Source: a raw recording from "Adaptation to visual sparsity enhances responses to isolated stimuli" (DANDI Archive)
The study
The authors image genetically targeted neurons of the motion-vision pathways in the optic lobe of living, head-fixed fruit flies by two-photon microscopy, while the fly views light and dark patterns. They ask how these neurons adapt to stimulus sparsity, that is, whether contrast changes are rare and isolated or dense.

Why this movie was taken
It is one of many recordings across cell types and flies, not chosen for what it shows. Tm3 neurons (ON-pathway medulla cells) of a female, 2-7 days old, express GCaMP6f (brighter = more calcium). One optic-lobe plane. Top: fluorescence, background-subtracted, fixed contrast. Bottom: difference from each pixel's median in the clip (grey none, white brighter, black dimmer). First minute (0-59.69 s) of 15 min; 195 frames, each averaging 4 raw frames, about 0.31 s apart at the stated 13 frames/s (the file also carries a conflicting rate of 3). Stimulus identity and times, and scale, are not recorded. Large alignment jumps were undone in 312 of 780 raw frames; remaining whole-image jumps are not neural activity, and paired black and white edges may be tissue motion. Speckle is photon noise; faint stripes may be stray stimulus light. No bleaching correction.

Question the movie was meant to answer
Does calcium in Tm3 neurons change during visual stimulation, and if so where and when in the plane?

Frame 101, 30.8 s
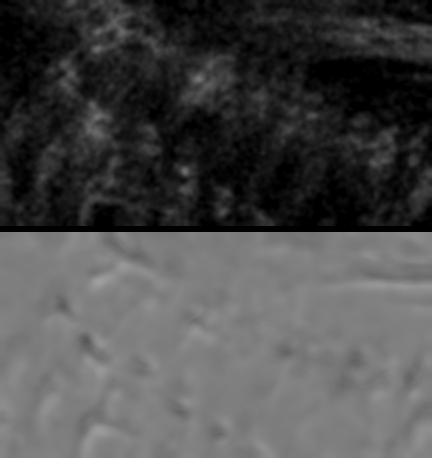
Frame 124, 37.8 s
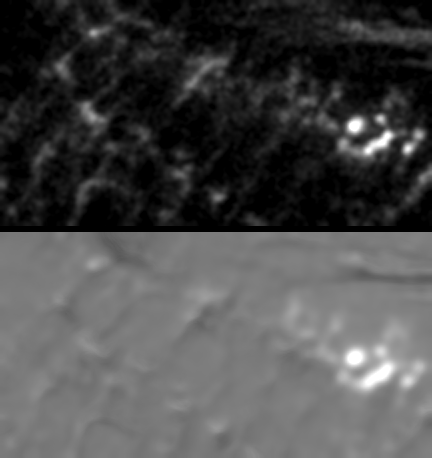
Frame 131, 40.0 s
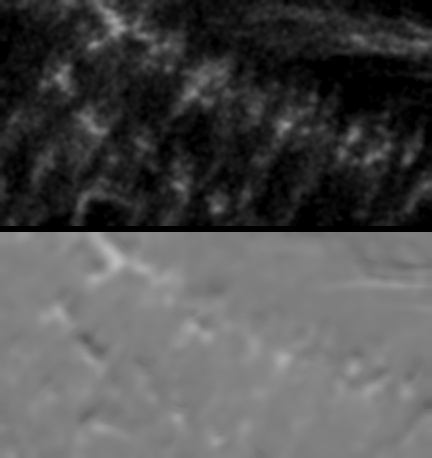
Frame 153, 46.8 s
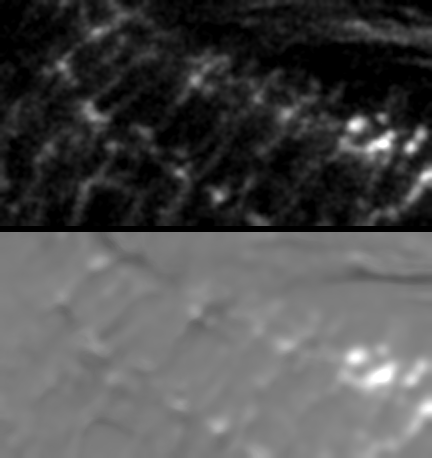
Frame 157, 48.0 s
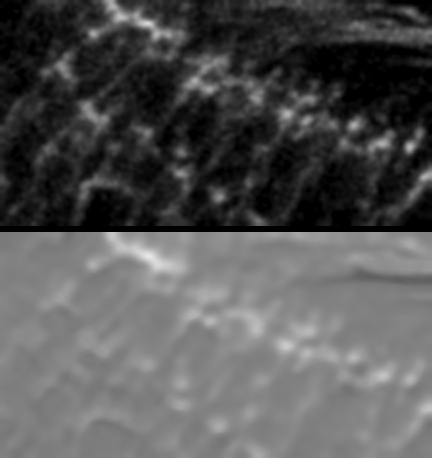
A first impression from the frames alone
Image displacement is locked to the sweep cycle. Seen: the image shifts away soon after each sweep (about 30.8, 40.0, 48.6 and 57.8 s) and returns at or just before the next (about 37.5, 46.5 and by 56.0 s). Tissue position and calcium phase are therefore correlated, so most quiet spells coincide with the displaced position. Inference: either the fly moves its brain in step with the stimulus, for example by a visually evoked body or muscle response, or alignment is drawn to a different offset when the chain or stray stimulus light is bright. The first would be a behavioural readout hidden in the registration; the second is an artefact that could bias response amplitudes. Dimming at 18.2-18.8 s before the shift, and bright branches at 58.2 s in the shifted position, show that displacement is not the whole explanation of the dim row.

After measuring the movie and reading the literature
Image jumps between responses probably come from alignment
In one fly the whole picture jumps between two positions around four waves of visual response, and the shifted pictures number about as many as those whose alignment was altered in making the movie, so image processing is the likelier cause, although real movement of the brain has not been ruled out.

The decisive tests, raw pre-alignment offsets and the list of undone frames, could not be run, so the cause below is inferred for one movie.

Tm3 terminals in this fly light up in waves along the medulla, and the whole picture shifts between waves. That is in the pixels: landmarks on and off the chain move rigidly together by 12-19 display pixels between positions A and B. All 19 bright frames after 18 s fall in A, and B resumes about 2 s after 4 of 4 sweeps.

"Locked" is too strong. There are 17 switches for four sweeps, with extra flips between them; A begins about 5 s before the first of these sweeps; and 7 of 7 earlier response peaks bring no jump.

Alignment is the likelier cause. Twenty frames at switches are double exposures in quarter fractions, so most switches finish within about one raw frame. Landmarks keep their brightness, sharpness and pattern (r = 0.994). B covers 300-324 raw frames by different rules, and the record says jumps were undone in 312. I infer that these are the same frames, and that alignment failed mostly when the chain was dim.

Several results do not help this reading. The count would be the same if the authors had aligned a real movement correctly and the undoing re-exposed it. The change at 18 s passes through three sharp intermediate frames. Edge filling does not separate A from B. Another fly, other5, makes large steps with only two frames undone. Simulated activity bias reaches a few pixels and does not give the jump.

A smaller drift inside A follows calcium. Registering stabilised frames to an early template reproduces its horizontal direction at 4 of 4 sweeps, at about half size, but templates from the clip mean or sweeps do not.

No other movie of five shows two-position jumps tied to responses; one (Tm3) shows a smaller correlated displacement. Landmarks match poorly in three of the five, so those nulls are weak.

Processing could have produced the finding: the authors' alignment plus the undoing could make the jump, and averaging four raw frames makes the double exposures. The one-minute excerpt leaves only four sweeps.

The nearest paper I opened, PMC12214772, treats brain motion as a confound in calcium imaging of larvae. What is left is a caution: fixed-pixel traces from this clip mix position with activity, so amplitudes should be read from landmark-stabilised frames, in which the four sweeps remain clear.

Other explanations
1. REAL BRAIN OR HEAD MOVEMENT, correctly aligned by the authors and re-exposed by the undoing (about 15%). For: gives the same frame count; motion is rigid; timing correlates with 4 of 4 sweeps; the intermediate position at 18.2-18.8 s looks like motion; another fly (other5) moves by similar amounts with only 2 frames undone. Against: most switches finish within about 77 ms; no focus change; no jumps at 7 of 7 earlier peaks; extra flips outside sweeps; 0 of 5 other movies show it. Not excluded.
2. BRIGHT CHAIN ALONE pulling one whole-frame registration across the full distance (about 3%). Against: simulated bias mostly 1-3 px, at most 9 px in one double-exposed frame; no side peak in the landmark autocorrelation near 12 px.
3. TRACKING ERROR from the sweep (under 1%). Against: off-chain boxes agree; whole-frame correlation gives the same track (r = 0.99).
4. CHANCE alignment of failures with four sweeps, compatible with the artefact (p = 0.008).

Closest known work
NEAREST OPENED: PMC12214772 (passages): brain motion confounds two-photon calcium signals in freely moving Drosophila larvae. Same: motion mixing with calcium signal. Differs: real movement, larva, no two-position jumps tied to alignment. What is left as new: nothing biological, only a caution about this clip.
PMC10103069 (opened, passages): retinal muscles move the retina in response to visual motion. Same: visually evoked internal movement. Differs: retina, not medulla.
PMC5559509 (opened, passages): image motion can perturb inferred activity. Same: registration matters. Differs: proposes particle tracking; no passage seen on stimulus-locked bias.
PMC4754735, PMC9088923 (not opened, abstracts only): motion-correction methods.

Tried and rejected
- First tracker run printed nothing; a 14 px search range clipped shifts, widened to 26.
- Whole-image registration bias as cause of the big jump: too small.
- Column periodicity as a false lock: no autocorrelation side peak.
- Focus change: none after 23 s. Before about 15 s the plane differs (NCC 0.45-0.9), so early frames were left out of A/B comparison.
- Edge fill as a marker of undone frames: does not separate A and B.
- The count of about 313 used hand-picked transition frames; automatic counts give 300-324, so I claim the range, not an exact match.
- My first draft counted six early responses; peak detection gives seven.

